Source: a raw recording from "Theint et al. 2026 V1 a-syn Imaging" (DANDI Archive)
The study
Lewy body dementias involve alpha-synuclein aggregates in cortical neurons and impaired visual perception. The authors injected primary visual cortex (V1) of Thy1-jRGECO1a mice with alpha-synuclein pre-formed fibrils, which seed aggregates, or a control solution, and imaged the awake mice through a cranial window over the following months.

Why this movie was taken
It is one of many recordings collected to compare spontaneous and visually evoked activity. Here mouse 698, awake and head-fixed before a black screen, is filmed 6 months after injection; the file does not say which injection it received. Two-photon imaging of upper-layer V1 shows jRGECO1a, a red calcium indicator that brightens when neurons and their processes fire; it does not report aggregates. Left: fluorescence, fixed contrast. Right: same field, dF/F above each pixel's 30th percentile, smoothed, black 0% to white +65%; faint flickering grain is photon noise. Pixels 1.1 µm. The 59.6 s excerpt has 150 frames, 0.4 s apart, each averaging four raw frames, so brief events are blurred. Frames are rigidly aligned; depth motion remains and bleaching is uncorrected. No visual stimulus or event times. The excerpt was not chosen for its content and may be uneventful.

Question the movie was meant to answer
What spontaneous calcium activity, if any, occurs in this field, where and when, and do separate places change together or independently?

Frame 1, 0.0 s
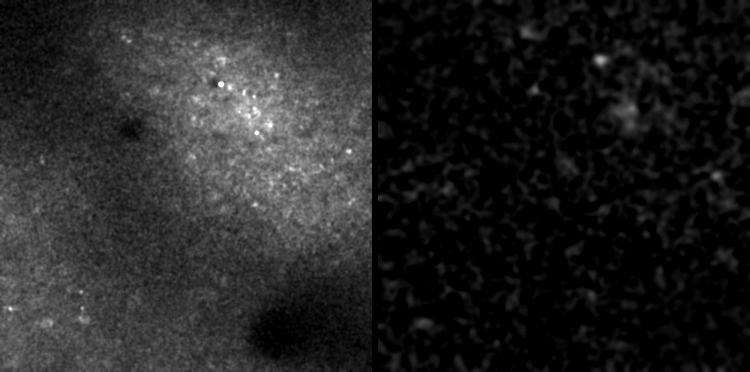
Upper-layer V1 is a dense mesh of dendrites, axons and synapses, with scattered cell bodies, fed by vessels that carry no indicator. In Thy1-jRGECO1a mice, mainly excitatory pyramidal neurons express the sensor. Spikes open voltage-gated calcium channels, and synaptic input can admit calcium through NMDA receptors; jRGECO1a binds that calcium and brightens, then dims over hundreds of milliseconds as pumps and exchangers clear it. With the screen black, activity should come mostly from recurrent cortical circuits, thalamic input and arousal. The recording asks whether these neurons fire together or separately six months after injection; one mouse of unknown treatment cannot show an effect of alpha-synuclein.

Here the neuropil glows most in a broad diagonal territory, while the dark lane and round voids are probably vessels or their shadows. The sharp, steady-looking puncta may be cut processes or indicator held in lysosomes, a known habit of red sensors, so their brightness alone does not mean firing.

Most of the tissue sits near baseline. A faint, diffuse patch a few tens of micrometres wide in the bright neuropil, plus a few compact spots nearby, suggests weak local calcium elevation, perhaps in neuropil and in single somata or dendrites. One frame cannot establish onset or synchrony, and a small focus shift could mimic some of it.

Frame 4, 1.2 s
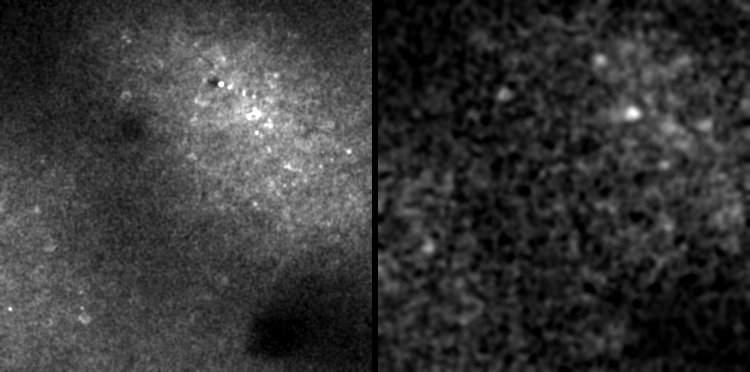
The upper-layer network appears to be entering a shared rise in calcium. The earlier local patch fades by 0.4 s. At 0.8 s the neuropil lifts faintly, mostly on the side of the bright territory away from the dark lane, and by 1.2 s it is raised on both sides of the lane, while the large void stays near baseline. So broad a rise probably reflects many dendrites and axons receiving common recurrent, thalamic or arousal-related drive.

Several compact sites stand out above it. The strongest lies within the cluster of puncta, where the first patch was. A second spot nearby also faded and returned, so these two places changed together. Beside the small void, a ring about the size of a soma becomes clearer, as expected if calcium rises in cytoplasm around a dim nucleus.

Focus drift could contribute: the small void's edge softens as the ring sharpens. Whether the sites decay at indicator speed will help separate firing from movement.

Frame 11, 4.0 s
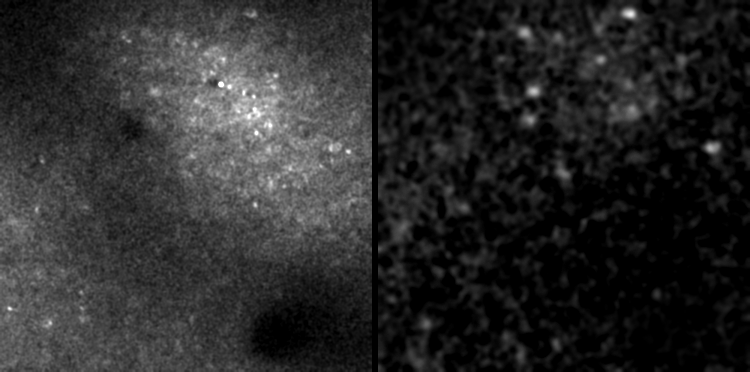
The first shared calcium rise is brief, but a larger one follows about 1.5 s later and draws in more cells. By 1.6 s neuropil has lost about half its lift or more, while the site in the puncta cluster fades more slowly, through 2.0 s. Its neighbour then strengthens to 2.4 s as that site stays weak, so the pairing seen earlier does not hold.

At 2.8 s neuropil rises about 14% in the bright territory and 21% across the dark lane. Two compact sites across the lane and one toward the large void light up with it. The cluster site and the soma-like ring beside the small void reach full brightness at 3.2 s, one step later, as neuropil stays raised. This fits common drive recruiting neurons at slightly different times.

The ring dims by more than half at 3.6 s, when another far-side soma brightens, and the cluster site collapses only at 4.0 s. In Thy1-jRGECO1a cortex the indicator can halve in under 0.2 s after a response [PMC6181368], so its longer signal suggests continued spiking. Several new upper sites appear at 4.0 s; a slight focus change could contribute.

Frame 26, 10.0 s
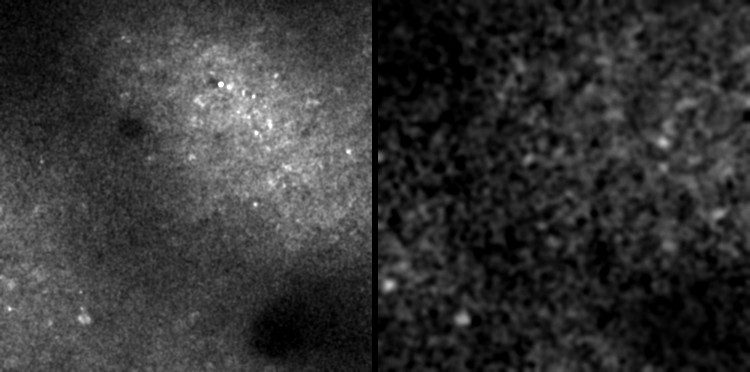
Two soma-sized sites in the bright territory dominate a sustained population rise and then fall quiet together. One lies just above the brightest punctum, the other beside a steady punctum on the far flank; both are probably pyramidal neurons. Both are strong by 4.4 s and bright together at 5.6–6.0 s, but the flank site dips at 6.4 and 7.2 s and recovers each time while the upper one fades more smoothly. Overlapping activity with different timing suggests partly shared drive and separate bursts.

Neuropil stays raised from 5.6 to 8.0 s, by about 10% in the bright territory and less across the dark lane, so shared input probably lasted more than two seconds. At 8.0 s the upper signal has shifted sideways, perhaps to another cell or process, and the flank site has a neighbour. By 8.8 s both sites and the neuropil are near baseline.

Neuropil then climbs again, to about 15% in the bright territory by 10.0 s, with only weak compact sites, two of them across the lane. This fits synaptic and dendritic calcium with few spiking somata in this plane. The focal plane may favour these two cells, so focus could help explain their long prominence.

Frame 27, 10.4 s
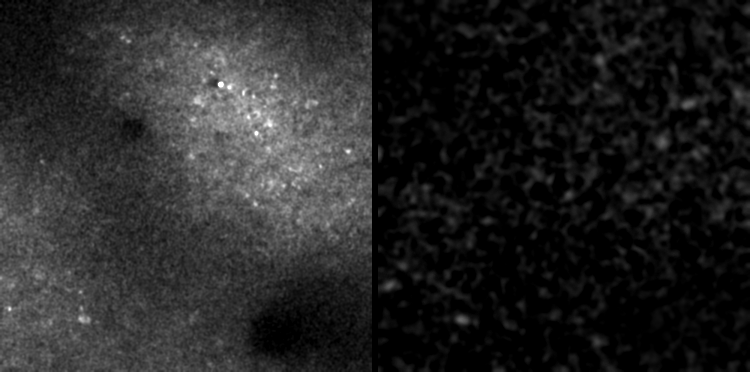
The shared neuropil signal collapses within one 0.4 s step on both sides of the dark lane, from about 15% to 3% in the bright territory and from 9% to 1% across the lane, so the population rise at 10.0 s has ended. If common input to many dendrites and axons stopped, pumps and exchangers would clear their calcium and jRGECO1a would dim everywhere at once. The speed is plausible: half-decay in Thy1-jRGECO1a visual cortex is 0.11–0.18 s [PMC6181368].

The compact sites mostly fade with it, but unevenly. The two across the dark lane weaken yet remain above their surroundings, as does a site at the edge of the puncta cluster, also lit at 10.0 s. Another site farther down the bright territory is nearly gone. A lingering residue fits cells or processes that carried a larger calcium load or fired slightly longer.

Nearly all steady puncta keep their brightness, which argues against a general loss of light or a large depth shift. The simultaneous fall is therefore reasonable evidence that population activity dropped together, though a small focus change cannot be excluded.

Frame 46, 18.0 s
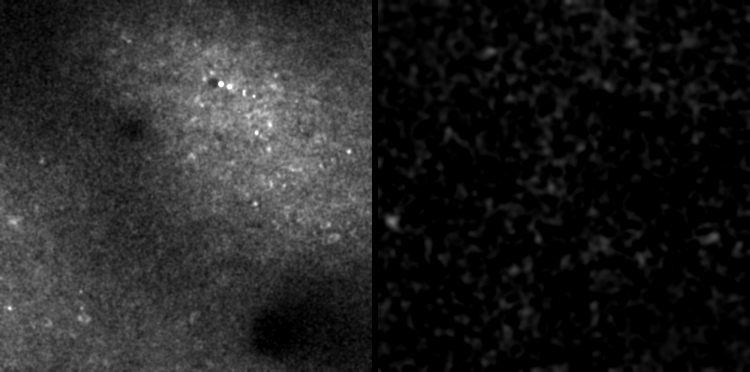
Small groups of neurons take turns firing over weak, shared neuropil fluctuations. At 11.6 s calcium is raised mainly in the upper bright territory. At 12.0–12.4 s the lift is larger across the dark lane, where a far-side soma becomes strongly active, and a soma-sized site toward the lane joins. Two further sites nearby peak together at 13.2–13.6 s. Local spiking is therefore only loosely tied to the population signal.

These central sites persist into 14.4 s, and the stronger member switches, suggesting separate neurons. A different cell on the upper flank, beside another punctum, is then briefly the brightest, rising and falling within about 0.8 s as a short burst would. The far-flank neuron active from 4.4 to 8.4 s stays quiet.

Almost everything dims from 15.2 to 16.0 s. The puncta keep their brightness, so shared input probably paused rather than light being lost. At 16.4 s neuropil and the far-side soma rise again without the central group. By 18.0 s most tissue is near baseline; the far-side soma and a ring-shaped soma near the large void retain weak calcium signals. Fine structure changes slightly near 12 s, so a small focus drift may have helped replace the earlier cells.

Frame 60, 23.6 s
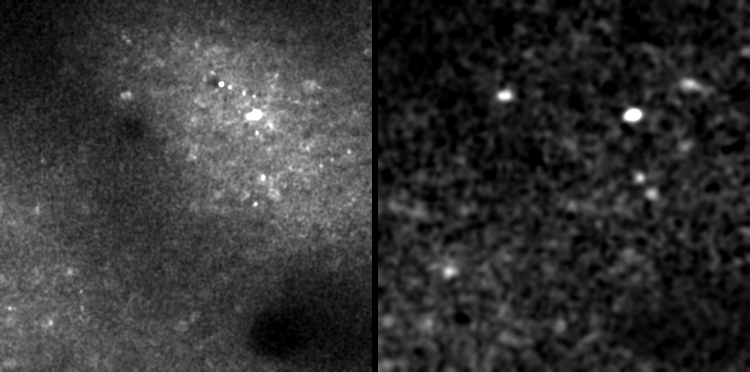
After several seconds of sparse, alternating firing and a brief lull, two groups of neurons become active in quick succession. Neuropil flickers by a few percent from 18.4 to 22.0 s. A cell high in the bright territory fires at 18.4 s, one at the field border at 18.8–19.2 s, and one below the puncta cluster, with a lane-edge partner, at 22.0 s. They take turns, suggesting largely independent firing. At 22.4–22.8 s nearly everything is at or below baseline.

At 23.2 s, as neuropil rises on both sides of the lane, sites deep in the bright territory, along its lane edge and across the lane toward the large void light up together. By 23.6 s the brightest are the puncta-cluster neuron, the ring-shaped soma beside the small void, an upper-flank site and one across the lane. Weaker members include a site deeper in the territory and a far-side soma. The cluster neuron and small-void ring also fired together at 3.2 s, so this may be a recurring group under shared drive.

Some puncta weaken at 22.0 and 23.2 s, so slight movement may sharpen the onset. The ring-shaped soma across the lane was already dim in the preceding lull, so its absence is not strong evidence of a swap.

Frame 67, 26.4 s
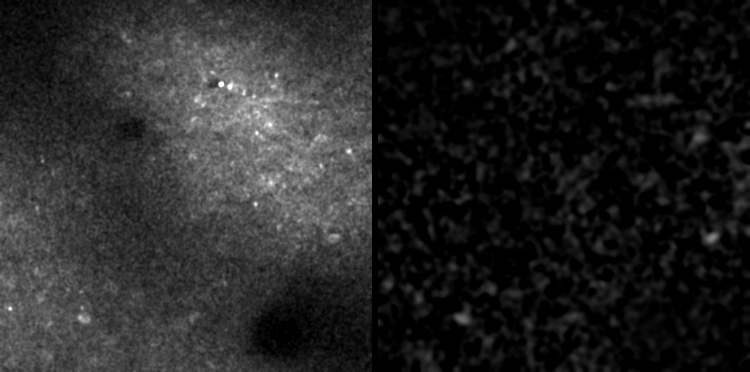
The group seen at 23.6 s breaks up at different rates while shared calcium stays raised, and activity passes to other cells toward the large void. The puncta-cluster neuron is still bright at 24.0 s, about half as strong at 24.4 s and nearly gone at 24.8 s. The small-void ring declines over about 1.6 s. Because jRGECO1a clears faster than that, such slow fades at fixed positions suggest spiking that tapers off. The site across the lane falls in one step, as after a brief burst, while the ring-shaped soma nearby recovers; a slight focus change could contribute.

By 24.8 s another ring-shaped soma, at the bright territory's edge toward the large void, rises. A ring across the lane joins at 25.2 s, and at 25.6 s the edge ring and a cell at the field border are the brightest. Neuropil is raised by roughly 5–11% from 24.4 to 26.0 s on both sides of the lane, so this handover happens during common drive. The border cell falls by more than half at 26.0 s, but the ring lingers to 26.4 s, probably a longer burst.

At 26.4 s neuropil returns to baseline on both sides. The steady puncta hold, so this is probably a real end to the shared rise.

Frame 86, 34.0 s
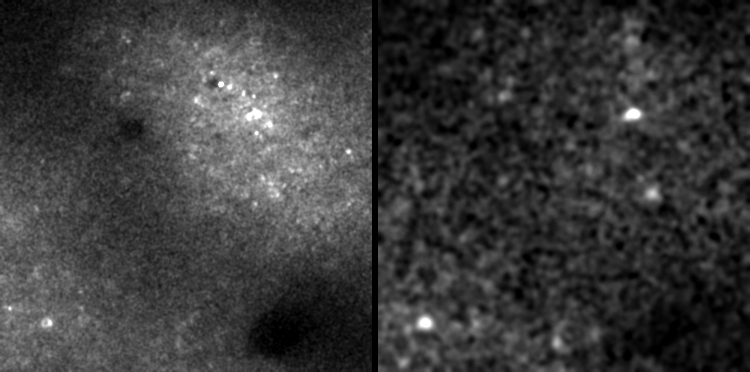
Different small groups of neurons take turns, sometimes during shared neuropil rises and sometimes without them. At 27.6 s neuropil is below baseline and only weak sites remain, including a soma next to the ring near the large void and a far-side soma. By 28.8 s neuropil lifts broadly, with a modest site beside the brightest punctum. That site fires strongly at 30.0 s over baseline neuropil, together with a cell farther up. At 30.4 s neuropil drops by about 8–9% on both sides of the lane. The puncta hold their brightness, so a real pause in input is likelier than absorption or a large focus shift.

At 32.8 s a close pair across the lane toward the large void is strongly active under near-baseline neuropil, joined by a site deep in the bright territory that peaks at 33.2 s. The same three cells were active at 23.2 s, so they may share input although two lie about 200 µm from the third. A cell near the puncta brightens at 33.6 s as neuropil builds.

At 34.0 s neuropil is up about 13% on both sides. The puncta-cluster neuron and a far-side soma over 300 µm away are brightest, with a deeper site and the small-void ring weaker. All four were also active at 23.6 s, which supports a recurring group with common input.

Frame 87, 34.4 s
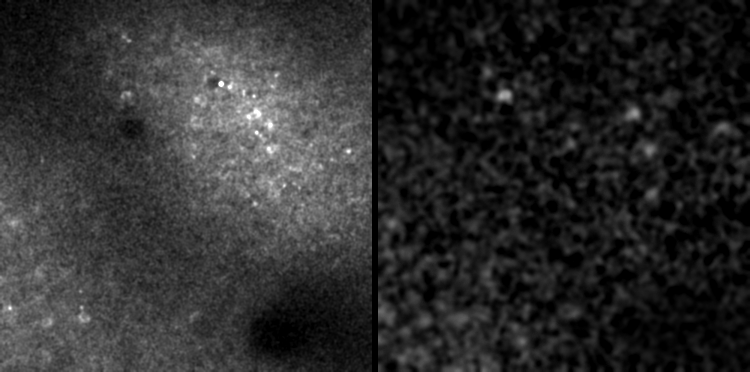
The shared calcium signal drops sharply within one 0.4 s step but does not vanish: neuropil falls from about 13% to 4% in the bright territory and from 14% to 8% across the dark lane. The puncta-cluster neuron halves, the deeper site in the bright territory also halves, and the far-side soma loses about two thirds of its signal. So the cells that peaked together at 34.0 s now dim together. Falls of this size fit calcium clearance once spiking slows, because jRGECO1a can halve in less than 0.4 s.

The ring-shaped soma beside the small void instead strengthens against its surroundings, having been only moderately bright at 34.0 s. It fired with the cluster neuron at 3.2 and 23.6 s, so it probably belongs to the same loose group but peaks slightly later here. Weak sites also appear below the cluster and toward the far flank, so a few cells may be newly active as population input falls.

The steady puncta and the surrounding fine structure look much the same in both frames. A small focus change could still add to the far soma's large drop, but it is not needed to explain it.

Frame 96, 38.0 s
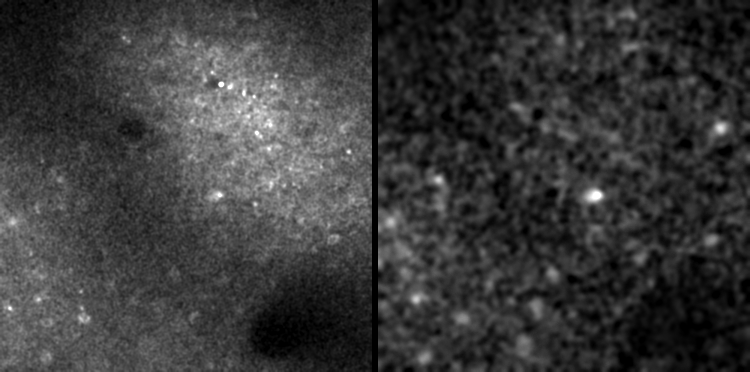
The group from 34.0 s briefly rekindles, activity then shifts to cells near the small void as the tissue moves, and a new shared calcium rise brings in a scattered set. At 34.8 s the puncta-cluster neuron is fully bright again and the far-side soma recovers with it, with another cell farther along the far side. Their second joint rise strengthens the case for common input.

By 35.2 s a site above the small void's bright-territory side lights up. A close neighbour joins at 35.6 s and outlasts it to 36.8 s. This sequence is insecure: puncta weaken, fine structure turns into streaks, and the image departs most from its usual pattern at 36.4 s, so movement probably helped bring these cells into view. Neuropil is modestly raised until 36.0 s.

At 37.6 s neuropil is near baseline, yet a far-flank site and sites across the lane are bright, including a ring-shaped soma. By 38.0 s neuropil rises about 11% in the bright territory and 16% across the lane, and a soma-sized site at the lane's edge becomes the brightest, consistent with common drive recruiting one strongly spiking neuron. Across the lane the ring holds or dims slightly while neighbours strengthen, so local firing stays partly independent.

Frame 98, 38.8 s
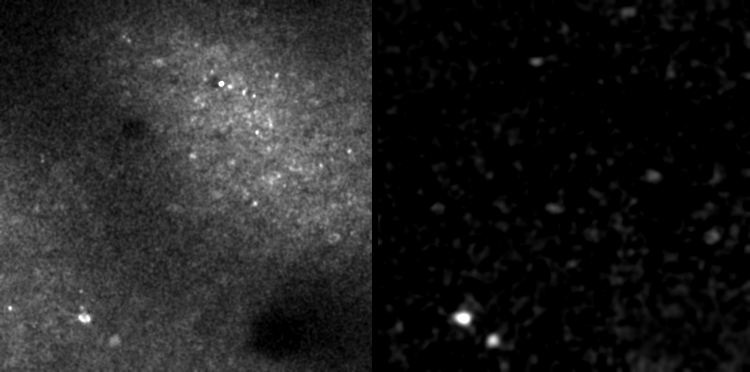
Two neighbouring neurons across the dark lane become strongly active during the tail of the population rise and stay bright after it ends, so their spiking outlasts the shared drive. The larger one was already a ring-shaped soma with raised calcium at 37.6–38.0 s. It brightens sharply by 38.4 s and stays high at 38.8 s, its fixed position favouring real firing, probably a burst. Its smaller neighbour, barely visible at 38.0 s, rises alongside by 38.4 s and holds at 38.8 s, suggesting shared local input. They are not the pair seen at 32.8 s, which lay nearer the large void.

The lane-edge neuron dims in two steps, bright to weaker to nearly gone, as expected if a short burst stops and calcium is cleared. Neuropil falls from about 11% to 6% in the bright territory and from 16% to 12% across the lane at 38.4 s, then to just below baseline by 38.8 s.

The steady puncta keep their brightness through this fall, so shared input probably stopped. A small focus change could still have helped reveal the smaller neighbour.

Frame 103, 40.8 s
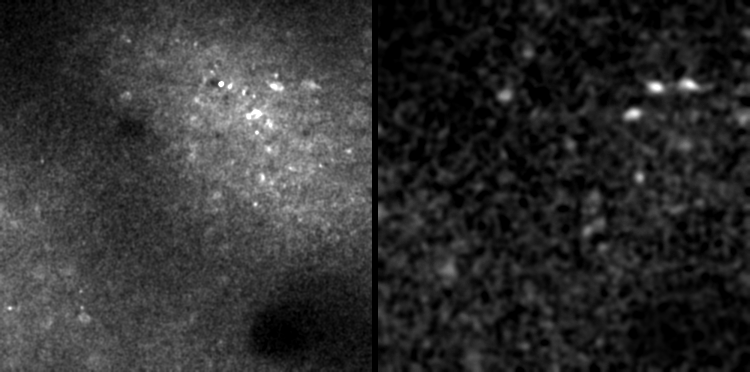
Activity passes from the neuron across the dark lane to a group in the upper bright territory, which is active in two episodes. The far neuron stays bright to 39.2 s, is still strong at 39.6 s and falls to a weak signal by 40.0–40.4 s, its faint ring remaining in place: spiking ends and calcium is cleared. Its smaller neighbour halves at 39.2 s and fades over the next two steps, which fits clearance too.

Neuropil rises modestly at 39.2–39.6 s. By 39.6 s the puncta-cluster neuron fills with signal alongside two others, fitting shared drive with selective spiking. All three collapse at 40.0 s as neuropil drops about 15% on both sides of the lane. jRGECO1a clears fast enough for this, and the puncta keep their brightness, so a sudden pause in population activity is likelier than absorbed light or a large focus change.

A different upper-flank neuron then lights up at 40.4 s over quiet neuropil. By 40.8 s the cluster neuron and its upper partner from 39.6 s rejoin as neuropil lifts, but the third does not. The ring beside the small void rises too, as it has in earlier episodes of the cluster neuron. The repeated membership suggests common input, though shared movement could add to it.

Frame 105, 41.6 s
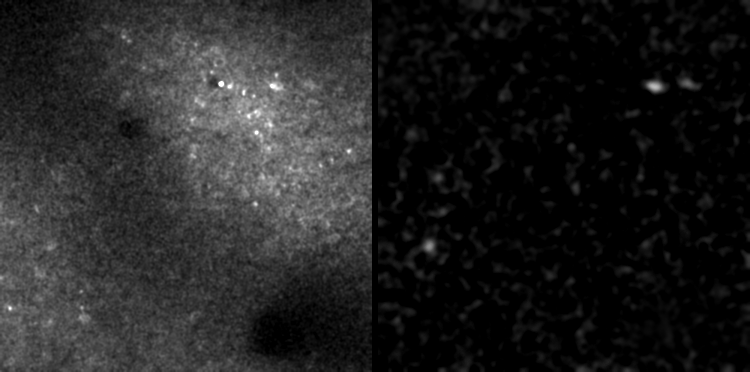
The upper-layer network falls quiet in steps, but neighbouring neurons do not clear their calcium together. Neuropil declines at 41.2 s and drops to or below baseline on both sides of the dark lane by 41.6 s, probably as shared input wanes. The puncta-cluster neuron dims by more than half, then almost disappears, and a smaller site below it follows.

Two adjacent sites on the upper flank last longest. Both weaken at 41.2 s, the outer one then being brighter; by 41.6 s the inner one has held or slightly recovered while the outer loses about half its signal. This reversal suggests separate cells or processes with different spiking, perhaps a renewed burst in the inner one. Across the lane, a compact site brightens by 41.2 s and nearly holds at 41.6 s while the neuropil falls around it, suggesting independent local activity.

The ring-shaped soma beside the small void also fades back from its rise at 40.8 s. The steady puncta and fine structure show no clear sign of a depth shift, so most of this quietening probably reflects calcium being cleared.

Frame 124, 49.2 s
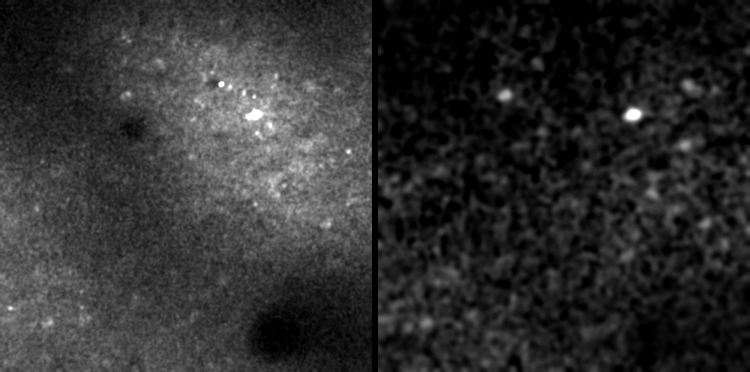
Single neurons and small groups keep firing through a mostly low population signal, until a shared calcium rise recruits the puncta-cluster group again. A ring-shaped soma toward the large void is active at 42.0–43.2 s and again, more strongly, at 46.0–46.4 s. A cell beside the brightest punctum fires at 44.4 s. All three events occur with neuropil no more than about 5% above baseline, so broad drive is not required.

At 47.2 s neuropil lifts by about 5% and a cluster of upper cells fires together: the one beside the brightest punctum, one just above it and several toward and above the small void. The punctum-side cell stays bright at 47.6 s, while its partners weaken. By 48.4–48.8 s neuropil is below baseline, with one neuron lit near the large void.

At 49.2 s neuropil is raised 7–9% on both sides of the dark lane. The puncta-cluster neuron is intensely bright, probably bursting again. The ring beside the small void, a deeper site and the far-side soma rise with it, the same partners as at 23.6 and 34.0 s. This repetition fits common drive to a particular set of cells with unequal spiking. Puncta dim slightly here, so movement may contribute.

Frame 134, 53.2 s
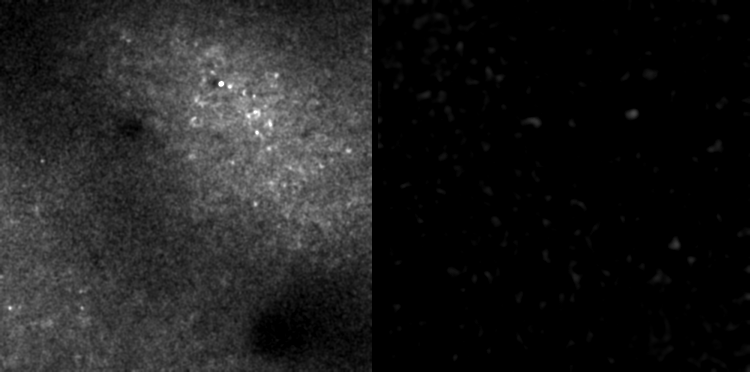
Activity passes from the puncta-cluster group to other small groups, and then the whole sampled network dims. The cluster neuron stays bright at 49.6 s and nearly loses its signal by 50.0 s. At 50.0 s a pair toward the large void, a site deep in the bright territory and one on its lane side light up, with another across the lane. The pair and the deep site were also active together at 23.2 and 32.8 s, so this looks like a second recurring group. At 50.4 s a different soma-sized site at the lane's edge appears.

At 50.8 s, while neuropil is raised on both sides of the lane, two cells between the small void and the lane become intense together, the upper one having begun at 50.0 s. The upper stays brightest at 51.2 s and both remain visible to 52.4 s, long after neuropil has fallen. Such persistence exceeds indicator decay, so the two probably kept spiking. The cluster neuron and far-side soma rise again at 52.4 s, the former peaking at 52.8 s with a mild neuropil lift.

By 53.2 s nearly all tissue is below baseline. The puncta keep their brightness, so input probably paused, though slow dimming over the recording makes this lull look deeper. One ring sits where the bright upper cell was, supporting a soma there.

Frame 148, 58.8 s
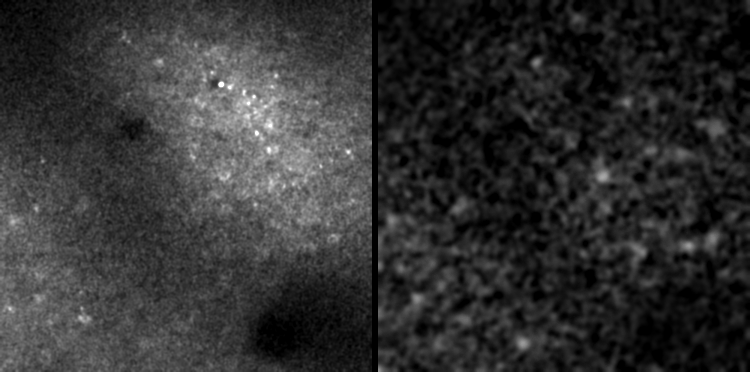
The network leaves its pause through several small rises in shared calcium and then a broader one, with a familiar group active first and other cells last. Until 54.4 s nearly everything is below baseline. The puncta-cluster neuron signals at 54.8 s with a slight neuropil lift and is quiet again by 55.6–56.0 s. It returns at 56.4 s and peaks at 57.2 s with neuropil only a few percent up. A site deeper in the bright territory rises with it, and the ring-shaped soma beside the small void climbs steadily from 56.4 to 58.0 s. These three have been active together repeatedly, so common input to a particular set of cells is likely.

By 58.0 s the cluster neuron and deeper site have faded, while the small-void ring persists and a site beside the brightest punctum and one across the lane are lit. At 58.8 s the neuropil rise is broadest, about 10% on both sides, while the large void stays darker. A ring-shaped soma toward the lane is now the brightest, with weaker sites near the large void and on the far side.

Small depth movement may help this turnover, as some rings fade and others appear. Shared drive with partly repeating membership remains the likeliest reading.

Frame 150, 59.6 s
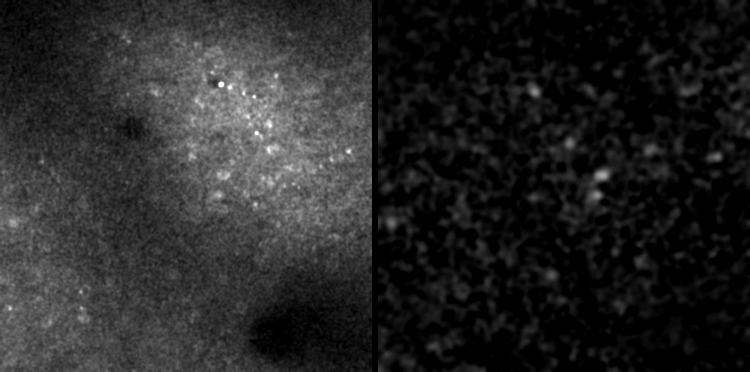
The shared calcium rise ends in steps while two neighbouring neurons toward the lane stay active, so their firing outlasts the population signal. Neuropil dims at 59.2 s and is near baseline on both sides of the lane by 59.6 s, probably as common input wanes and calcium is cleared. The ring-shaped soma holds its signal throughout, and a cell just below it strengthens by 59.6 s, suggesting continued spiking with partly shared local drive. Across the lane, two sites brighten at 59.2 s but one nearly vanishes and the other weakens by 59.6 s; the site near the large void fades too.

Depth movement remains possible: in the upper territory, one compact spot is replaced by another more than a soma's width away in raw fluorescence.

Overall, the excerpt shows brief shared neuropil fluctuations of about 10%, during which more neurons are active, and small groups of cells that also fire without them. Some groups reassemble repeatedly, notably the puncta-cluster neuron with the small-void ring, a deeper cell and a far-side soma. Steady puncta make a general loss of light unlikely, but small focus changes limit how firmly single coincidences can be judged. No effect of alpha-synuclein can be inferred.

